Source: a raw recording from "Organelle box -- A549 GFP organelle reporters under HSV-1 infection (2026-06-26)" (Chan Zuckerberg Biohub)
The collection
Live A549 human lung adenocarcinoma cells, each well carrying one GFP-tagged organelle marker, were left uninfected or given mCherry-tagged herpes simplex virus 1 (HSV-1) at MOI 3 and imaged on a spinning-disk confocal. With this marker there are 32 infected fields (wells B3, C3) and 9 uninfected fields (well A3); fields of one well may overlap and are not independent replicates.

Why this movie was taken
It is one infected field of many, not chosen for what it shows. Top left: GFP-tagged SLC3A2, a plasma membrane marker, as a maximum projection that may not span the cells' whole depth. Top right: label-free phase. Bottom left: the virus's mCherry, which reports infected cells. Bottom right: Hoechst (DNA). The last three are single planes. Seven frames, at 0, 3, 6, 9, 12, 15 and 18 h after virus was added; 0.352 µm per pixel. Cells can move, divide or detach unseen between frames. Fluorescence is shown at fixed contrast with gamma 0.7, and the brightest parts can saturate; bleaching, drift and focus are uncorrected.

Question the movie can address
Do the plasma membrane marker, cell shape, nuclei and viral mCherry signal change over 18 h after virus is added, and if so when and in which cells?

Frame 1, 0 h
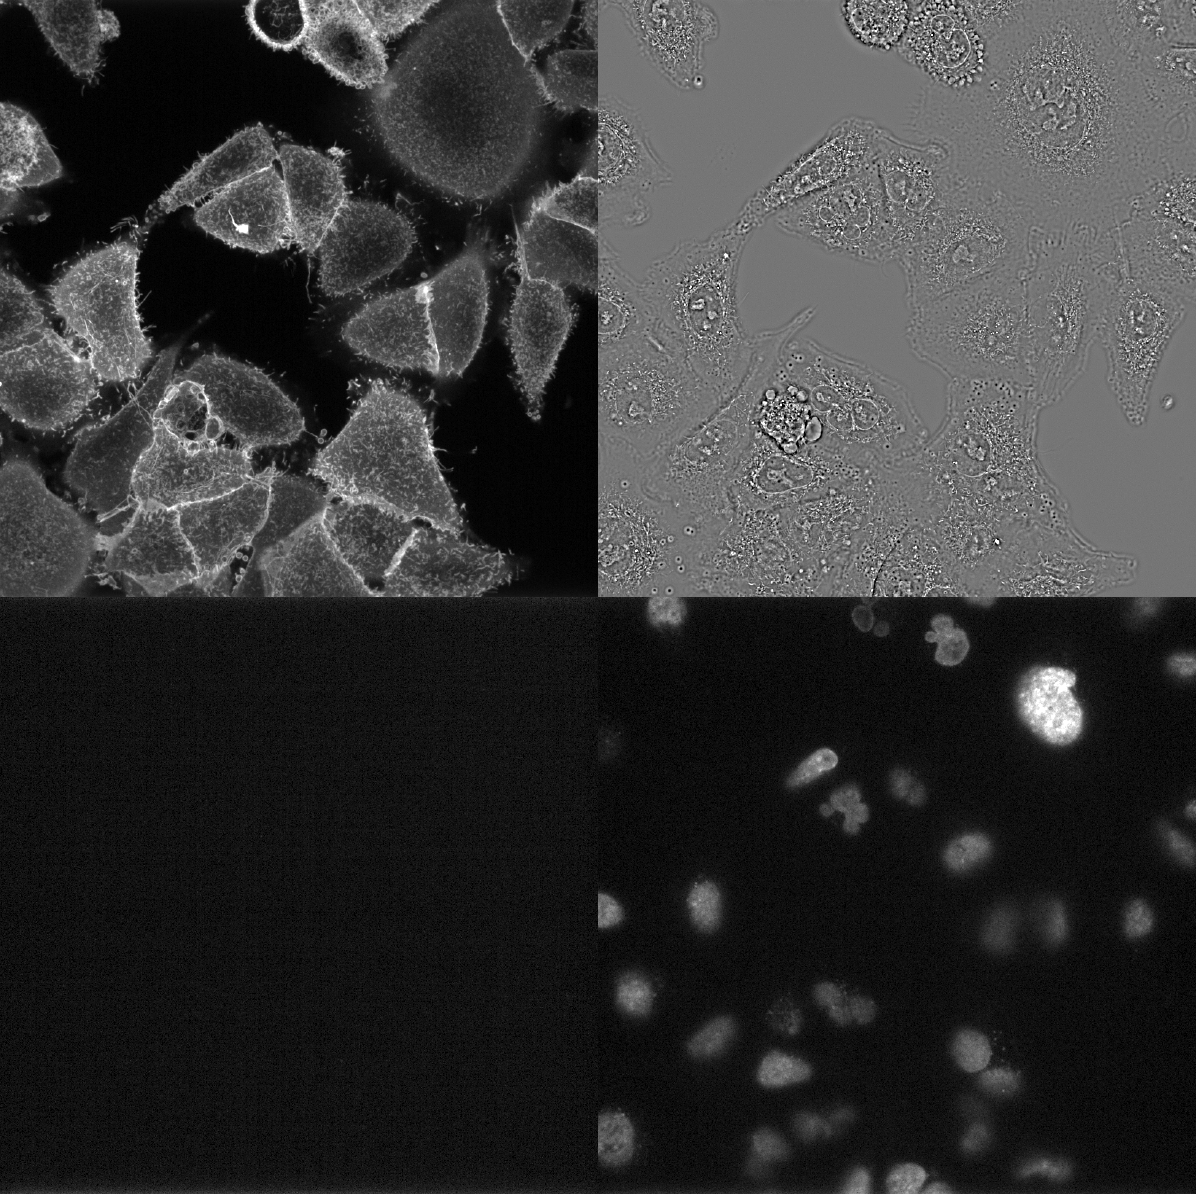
These A549 lung carcinoma cells carry GFP-tagged SLC3A2 (CD98 heavy chain), a single-pass glycoprotein that escorts amino acid transporters such as LAT1 to the cell surface and associates with β1 integrins, so it reports both the plasma membrane and its supply. HSV-1 is known from other work to fuse with cell membranes, send its capsid to the nucleus, express genes in waves, replicate DNA there and bud progeny through host membranes. The experiment asks whether surface, shape and chromatin change as viral mCherry accumulates.

At 0 h no cell has detectable mCherry, as expected before viral gene expression, though this cannot show which cells have taken up virus. Most cells are spread and adherent in loose islands. SLC3A2 outlines them, covers their surfaces with short microvillus-like protrusions and is brightest where neighbours meet, probably because two membranes are apposed there.

The population is already uneven. One very large cell has dim SLC3A2 and a huge, Hoechst-bright nucleus, probably polyploid; several nuclei are lobed. In the lower island a vacuolated, blebbed body with faint, speckled DNA is probably a dying cell, and cells at the upper edge are rounded. Such abnormalities therefore cannot later be credited to infection by themselves.

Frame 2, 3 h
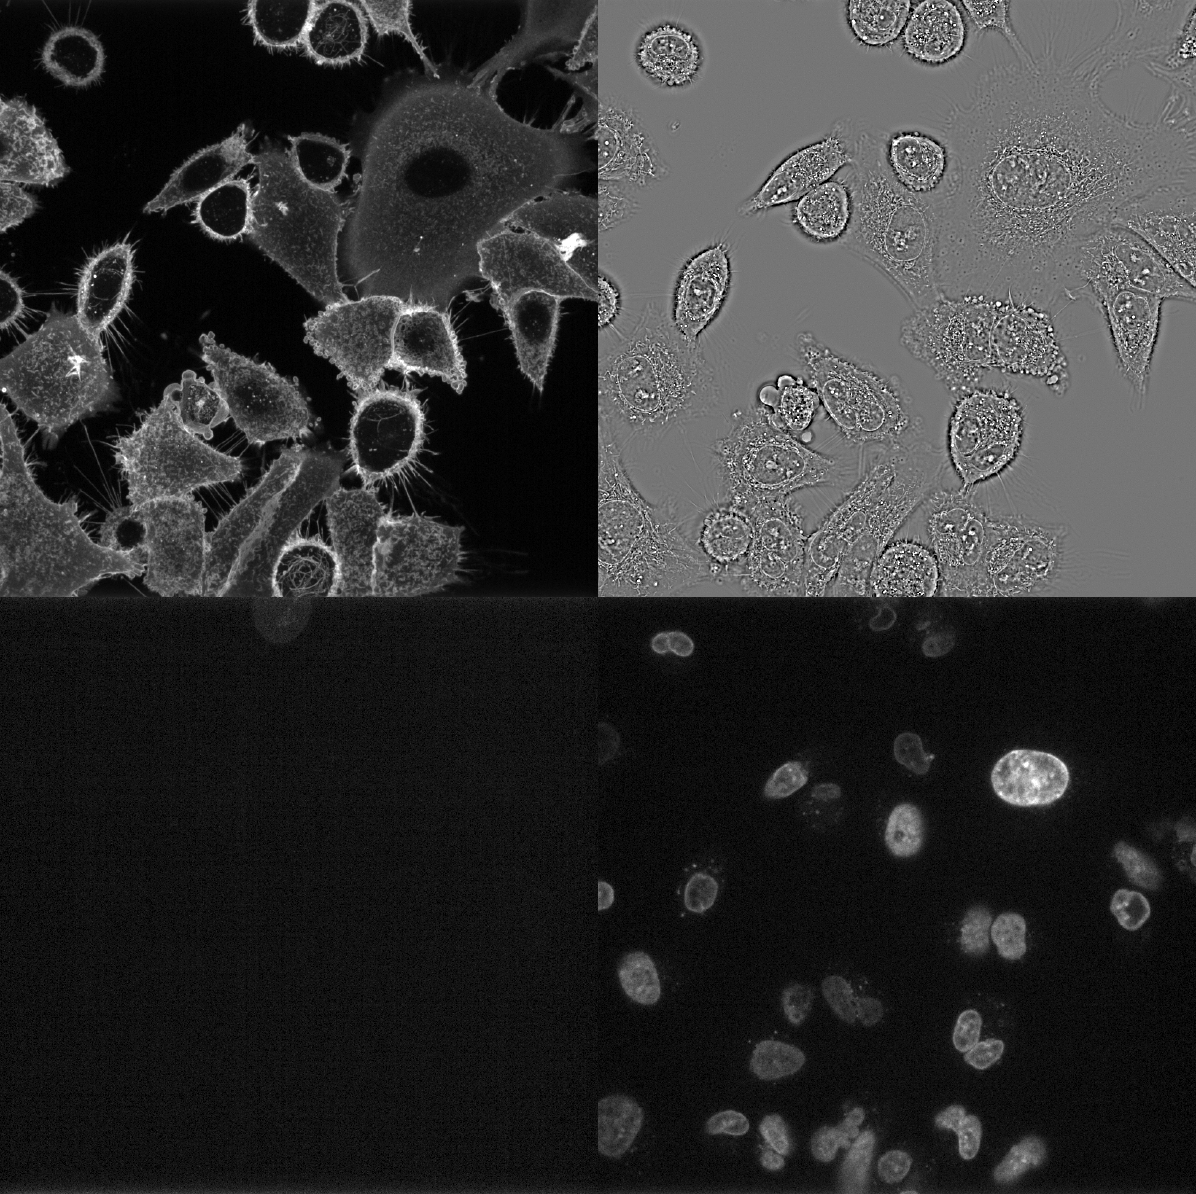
Between 0 and 3 h many cells let go of neighbours and substrate. In the upper small island some cells have rounded up, and elsewhere ovoid cells bear long SLC3A2-positive spikes, probably retraction fibres still anchored where the cell had spread. Their Hoechst-stained nuclei lack condensed mitotic chromosomes, so mitotic rounding is unlikely. HSV-1 is known from other work to round cells by loosening cytoskeleton and adhesion. In three uninfected fields most cells stay flat and keep spreading over the same interval, so handling alone is an unlikely cause, although those fields share one well.

The first clear mCherry is faint and confined to one cell at the upper edge, apparently one of those already rounded at 0 h. Its DNA forms a thin rim. Rounding therefore precedes detectable reporter in most affected cells, which may simply mean the reporter lags early viral expression.

Several nuclei without clear mCherry also look rimmed or hollow, possibly early chromatin margination; sharper focus also exposes such detail, but the uninfected nuclei stay filled. The giant cell still has one nucleus and is separated by SLC3A2 borders from two mononucleate neighbours, one with a strikingly hollow nucleus. SLC3A2's dark centres, including over the giant cell's nucleus, probably reflect a slab missing the upper and lower surfaces, not lost protein.

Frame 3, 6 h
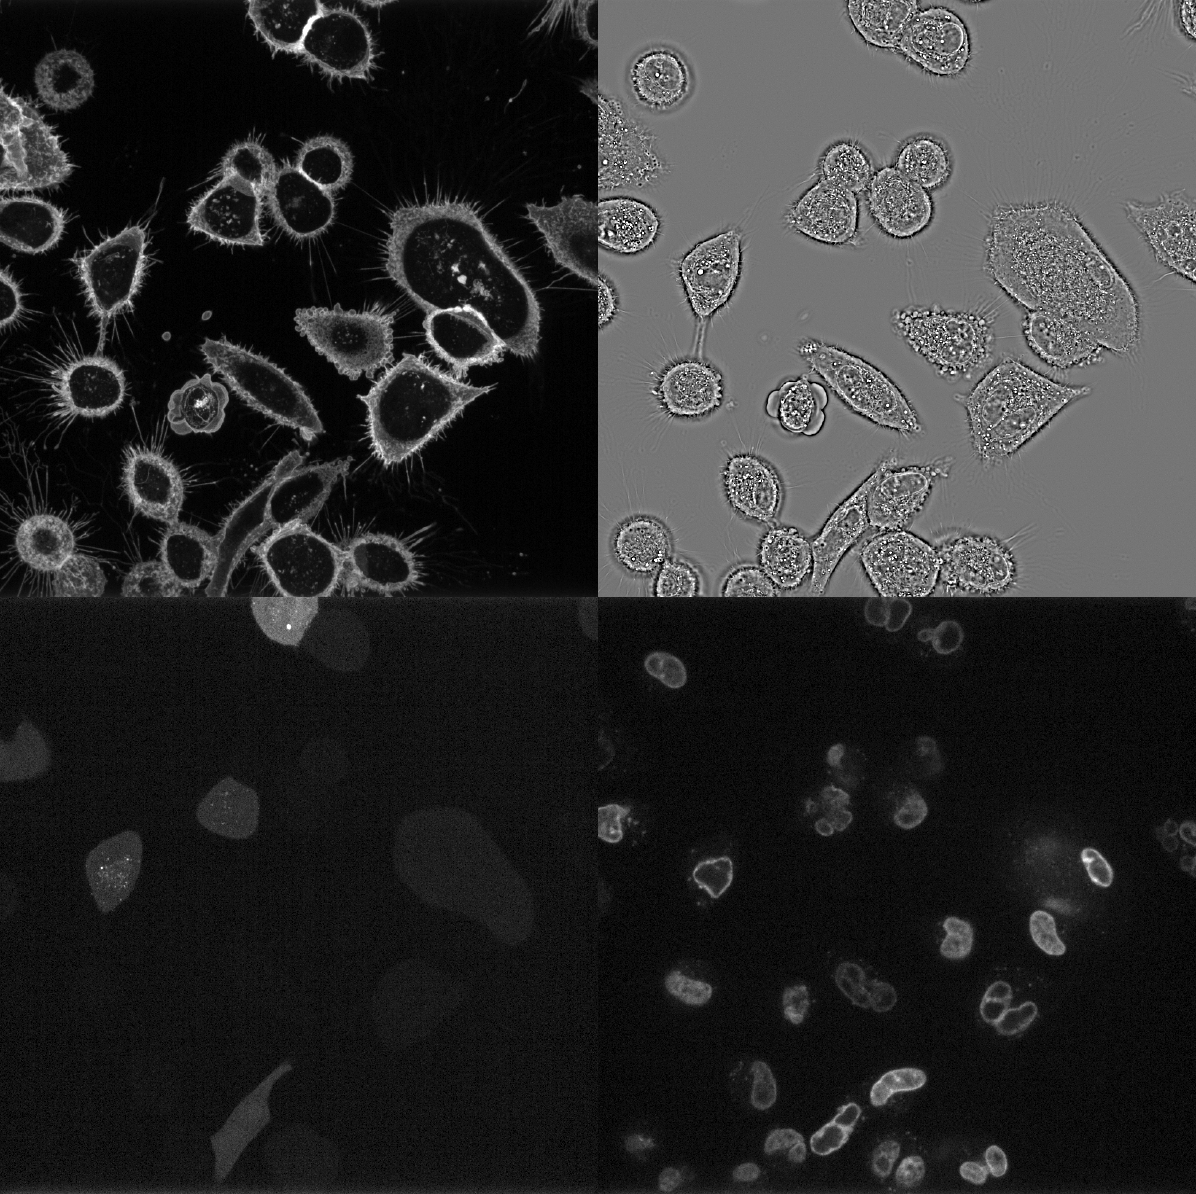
Between 3 and 6 h contraction spreads to most of the field while viral expression emerges in a scattered subset. SLC3A2-covered area falls from about three quarters of the field at 0 h to about half. Some cells leave fine membrane trails where they had been spread. As they retract they thicken, so their darker SLC3A2 centres probably reflect surfaces outside the slab; the spots there could be endosomes or surface folds.

The giant cell has probably fused with two neighbours. At 3 h SLC3A2 borders separated it from both; now both are gone from their places, and one compact oval with a fringe of SLC3A2-positive spikes fills the site, with no internal border and an even, faint mCherry level. It holds one normal-sized rimmed nucleus, and the giant nucleus is probably the blurred glow out of the focal plane. HSV-1's entry glycoproteins can also fuse neighbouring cells (PMC6191544). The merger itself fell between frames, so the neighbours' departure is not fully excluded.

mCherry is strongest in the upper-edge cell that showed it first, clear in four others and faint in several. The ovoid cell that was spiky and rim-nucleated at 3 h is probably now positive, strengthening the case for early chromatin margination. In it and in the positive elongated cell the nucleus is hollow and the reporter already brighter over it than over the cytoplasm, as expected if replication compartments push host DNA outward and a tagged viral protein gathers inside. Shape and reporter remain loosely coupled: a round, spiky neighbour of the ovoid cell has no clear mCherry.

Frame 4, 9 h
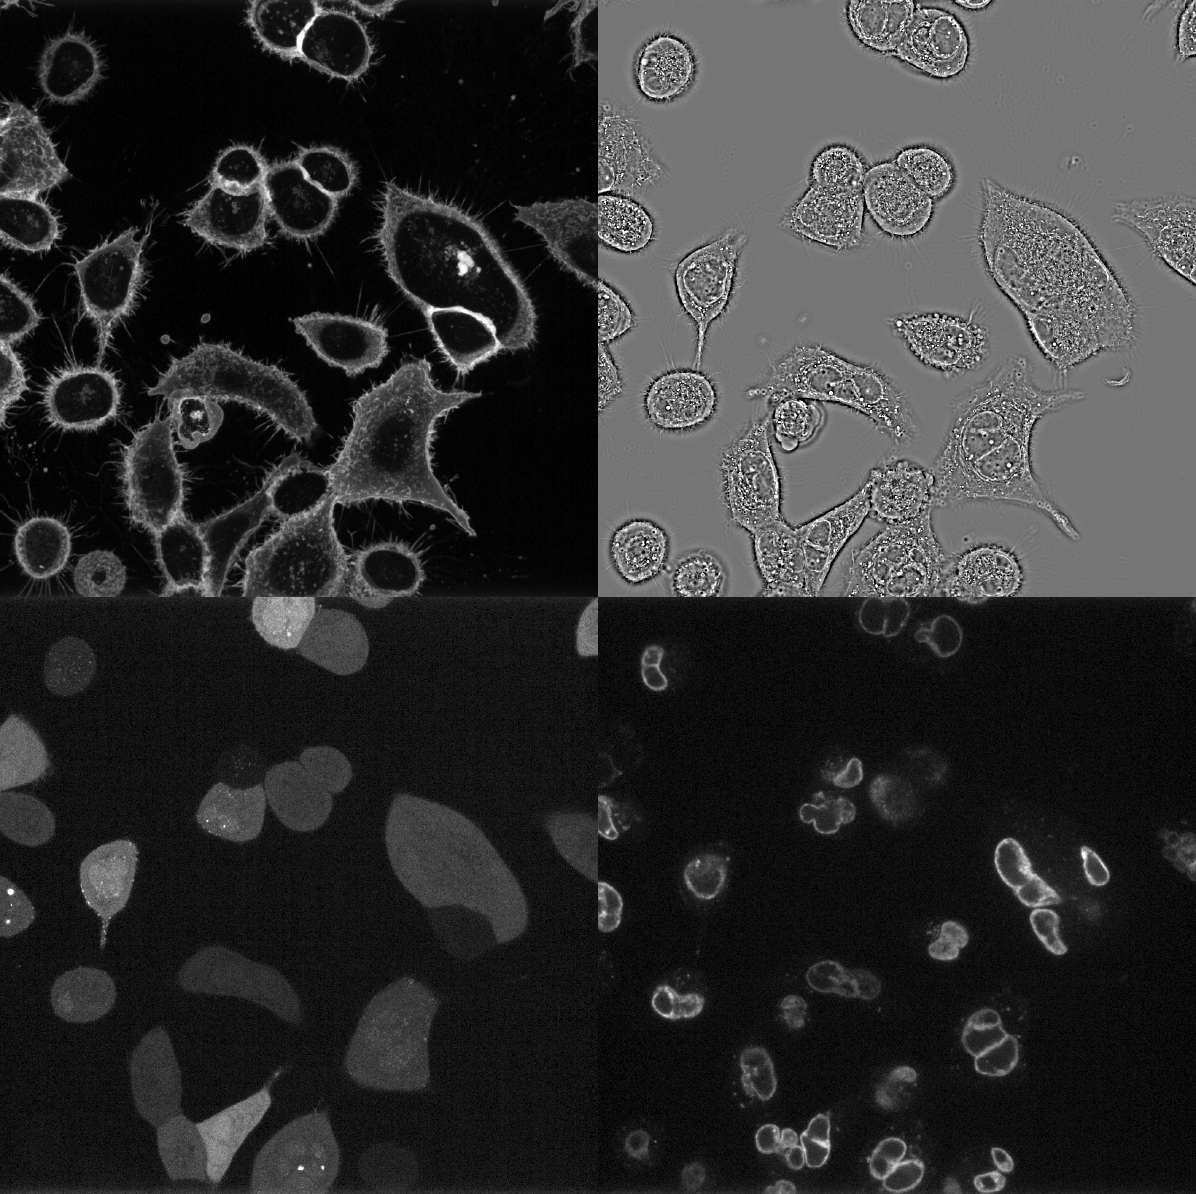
Between 6 and 9 h viral expression becomes general: most cells now carry mCherry at widely differing levels, including the round, spiky neighbour that lacked clear signal at 6 h. This staggered rise probably reflects differences in viral dose, entry time or cell state. The reporter is already modestly brighter over the nucleus than around it in about half the measurable cells, which suggests nuclear import or retention of a tagged viral protein. Bright mCherry puncta in several cells could be viral protein assemblies or vesicles.

The cell with two large nuclear lobes re-spreads with long processes, and the elongated cell above the blebbed body broadens; both are now clearly positive. Infection and renewed adhesion therefore coexist, and early rounding is reversible in these cells, although the SLC3A2-covered area of the whole field barely changes. Their SLC3A2-covered surfaces reappear as they flatten into the slab.

DNA rims sharpen around hollow interiors in about half the nuclei, including the re-spread cell's, consistent with expanding replication compartments; nuclei in uninfected fields stay filled. The small spindle cell without detectable mCherry keeps more filled chromatin. In the probably fused giant cell a large, folded nucleus comes into focus apart from the normal-sized one, as expected if several cells contributed nuclei. Its SLC3A2 spots have gathered into a bright internal cluster between them, possibly endosomal or Golgi membrane pooled from the merged cells.

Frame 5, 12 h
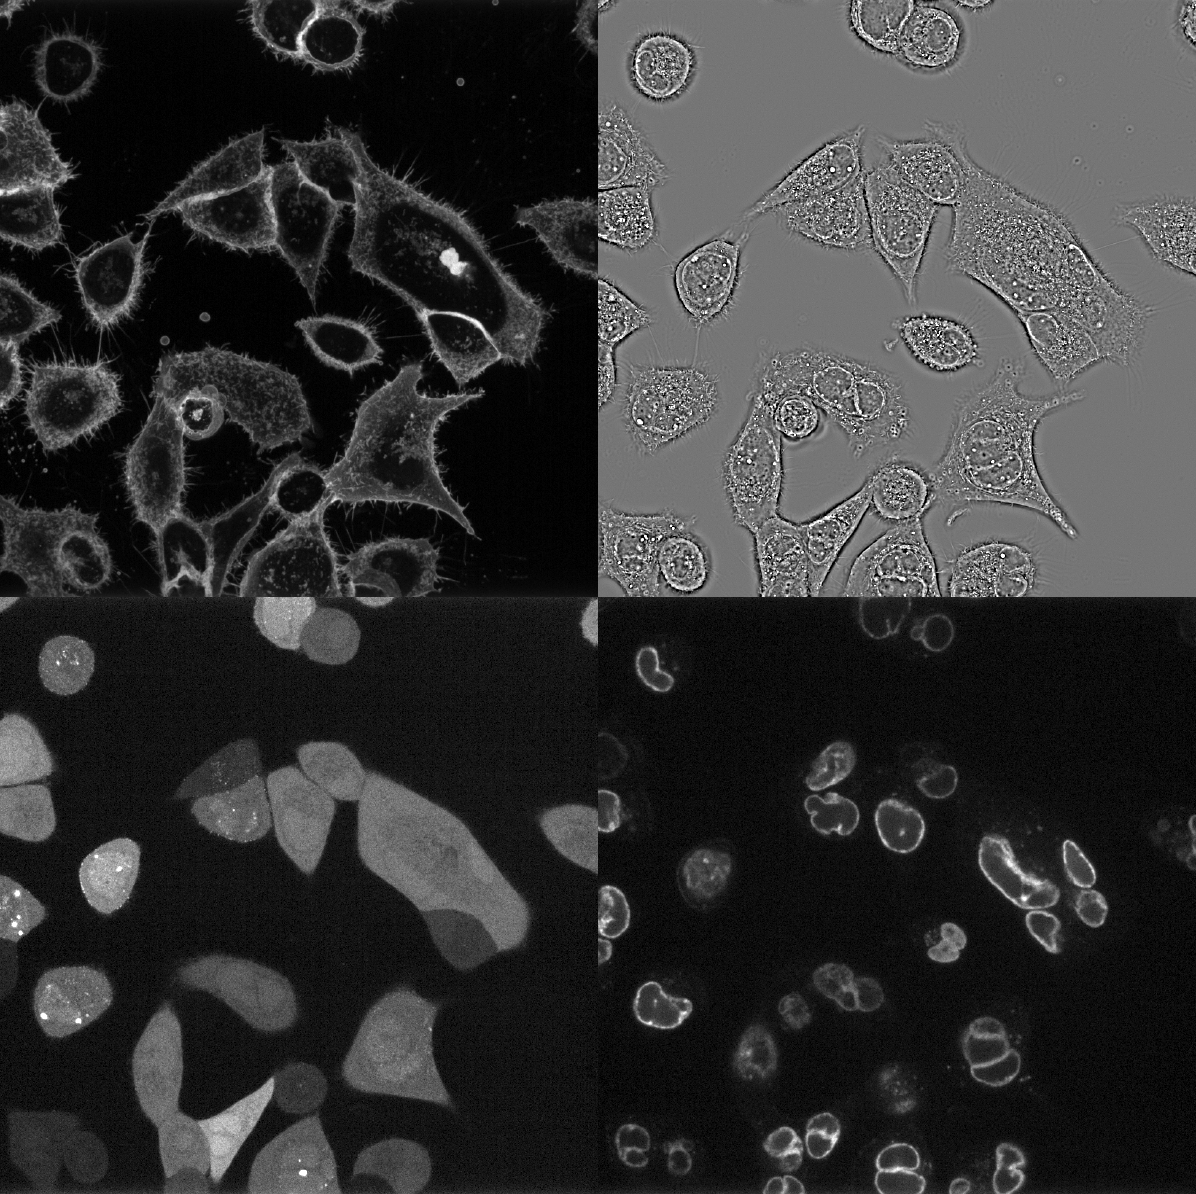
Between 9 and 12 h several cells re-spread even as viral expression climbs. The four rounded cells of the upper island flatten into angular shapes, one now abutting the giant cell, and the round, spiky cell broadens. Early rounding was therefore reversible in these cells and need not mark late infection. The recovery is partial: total SLC3A2-covered area rises only slightly, to about half the field, and the upper-edge pair and the small spindle cell stay compact.

mCherry rises in most cells, though not in the first-positive upper-edge cell, which has levelled off, and bright puncta multiply in several, consistent with viral protein assemblies or vesicles. The small spindle cell still lacks clear signal and keeps filled, lobed chromatin, while many brighter cells have thin DNA rims. The dimmest upper-island cell also retains patchy interior chromatin, loosely linking reporter level to nuclear remodelling. Sharp mCherry steps and SLC3A2 borders between neighbours argue against fusion there.

The giant cell now shows three separate nuclei in focus, one huge and curved and two of normal size, within one SLC3A2 outline and one mCherry level. Since it had one nucleus at 3 h beside two mononucleate neighbours, this strengthens the case that they fused. Its SLC3A2 cluster compacts among these nuclei, where mCherry is locally dimmer. Densely packed Golgi or recycling membranes probably exclude the reporter; whether infection or fusion drives this is unclear.

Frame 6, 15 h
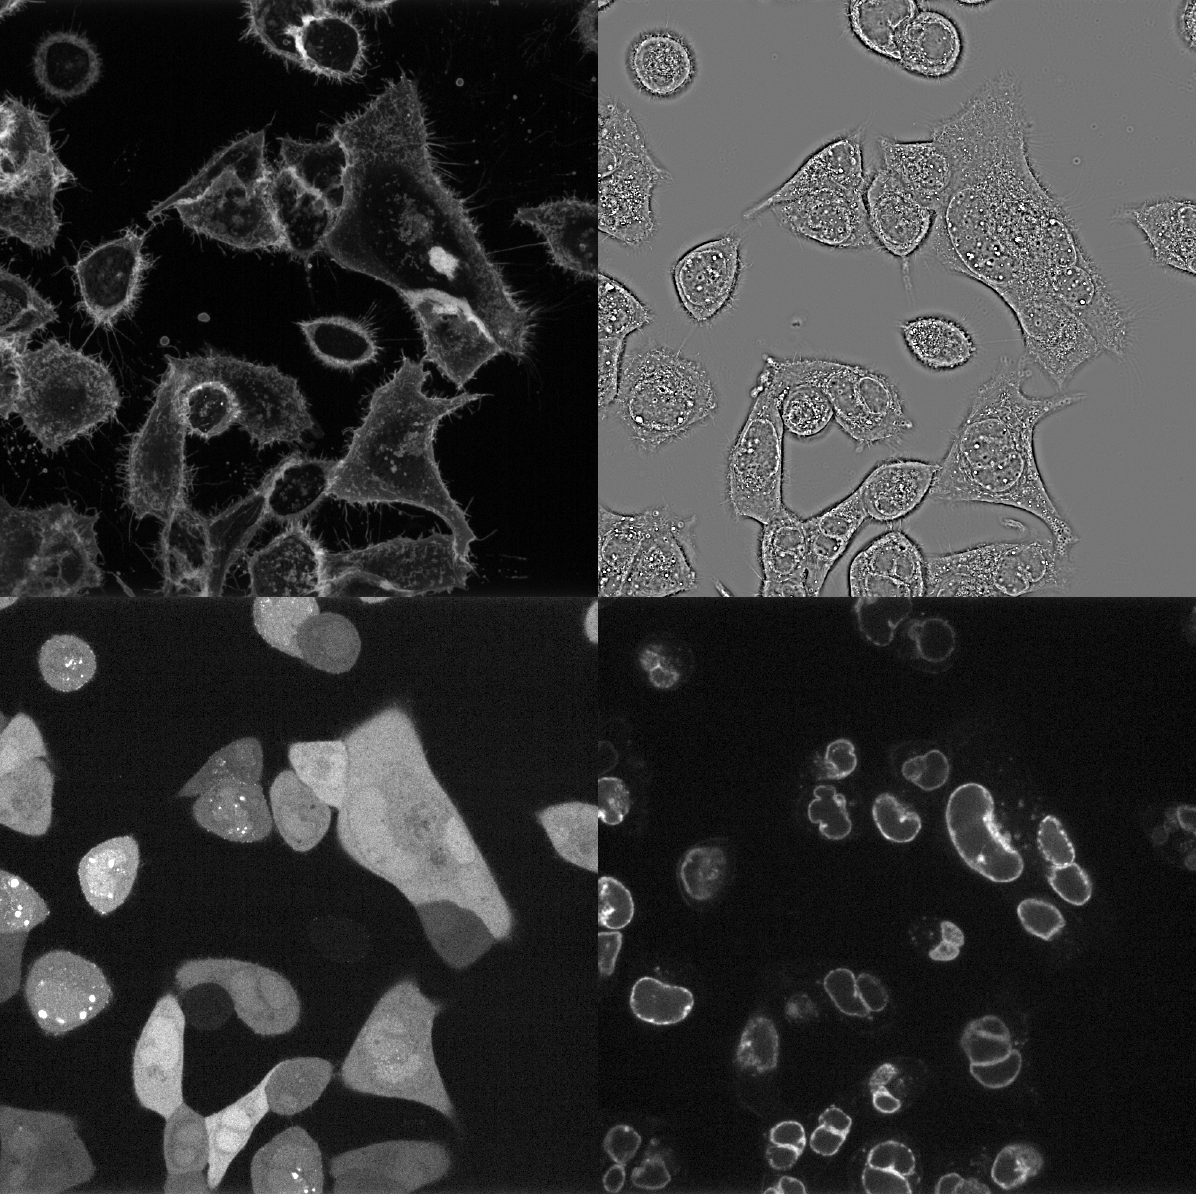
Between 12 and 15 h viral expression reaches the stragglers while many cells keep spreading; SLC3A2-covered area reaches its highest since 6 h. The small spindle cell is now faintly mCherry-positive, still with filled chromatin. The dimmest upper-island cell brightens as its patchy nucleus becomes rimmed, strengthening the link between expression and nuclear remodelling. The blebbed body also gains weak mCherry, so my "dying" label is less secure; it may still make protein or have taken it up.

The giant cell extends a broad sheet beyond the island, so its actin and adhesion machinery still works despite rising mCherry and its probable fusion. Its three nuclei share one cytoplasm with no SLC3A2 border between them. The reporter stands out over these nuclei, as it does over most measurable nuclei in the field; in the giant cell the nuclear excess over cytoplasm is about a fifth, little changed from 12 h, so it is a steady feature made more visible by the brighter signal. It suggests nuclear import or retention of a tagged viral protein.

Spreading is not uniform: one upper-island cell retracts to an oval, leaving a thin tail, and its already rimmed nucleus becomes notched. Puncta enlarge in some cells, probably through growth or coalescence.

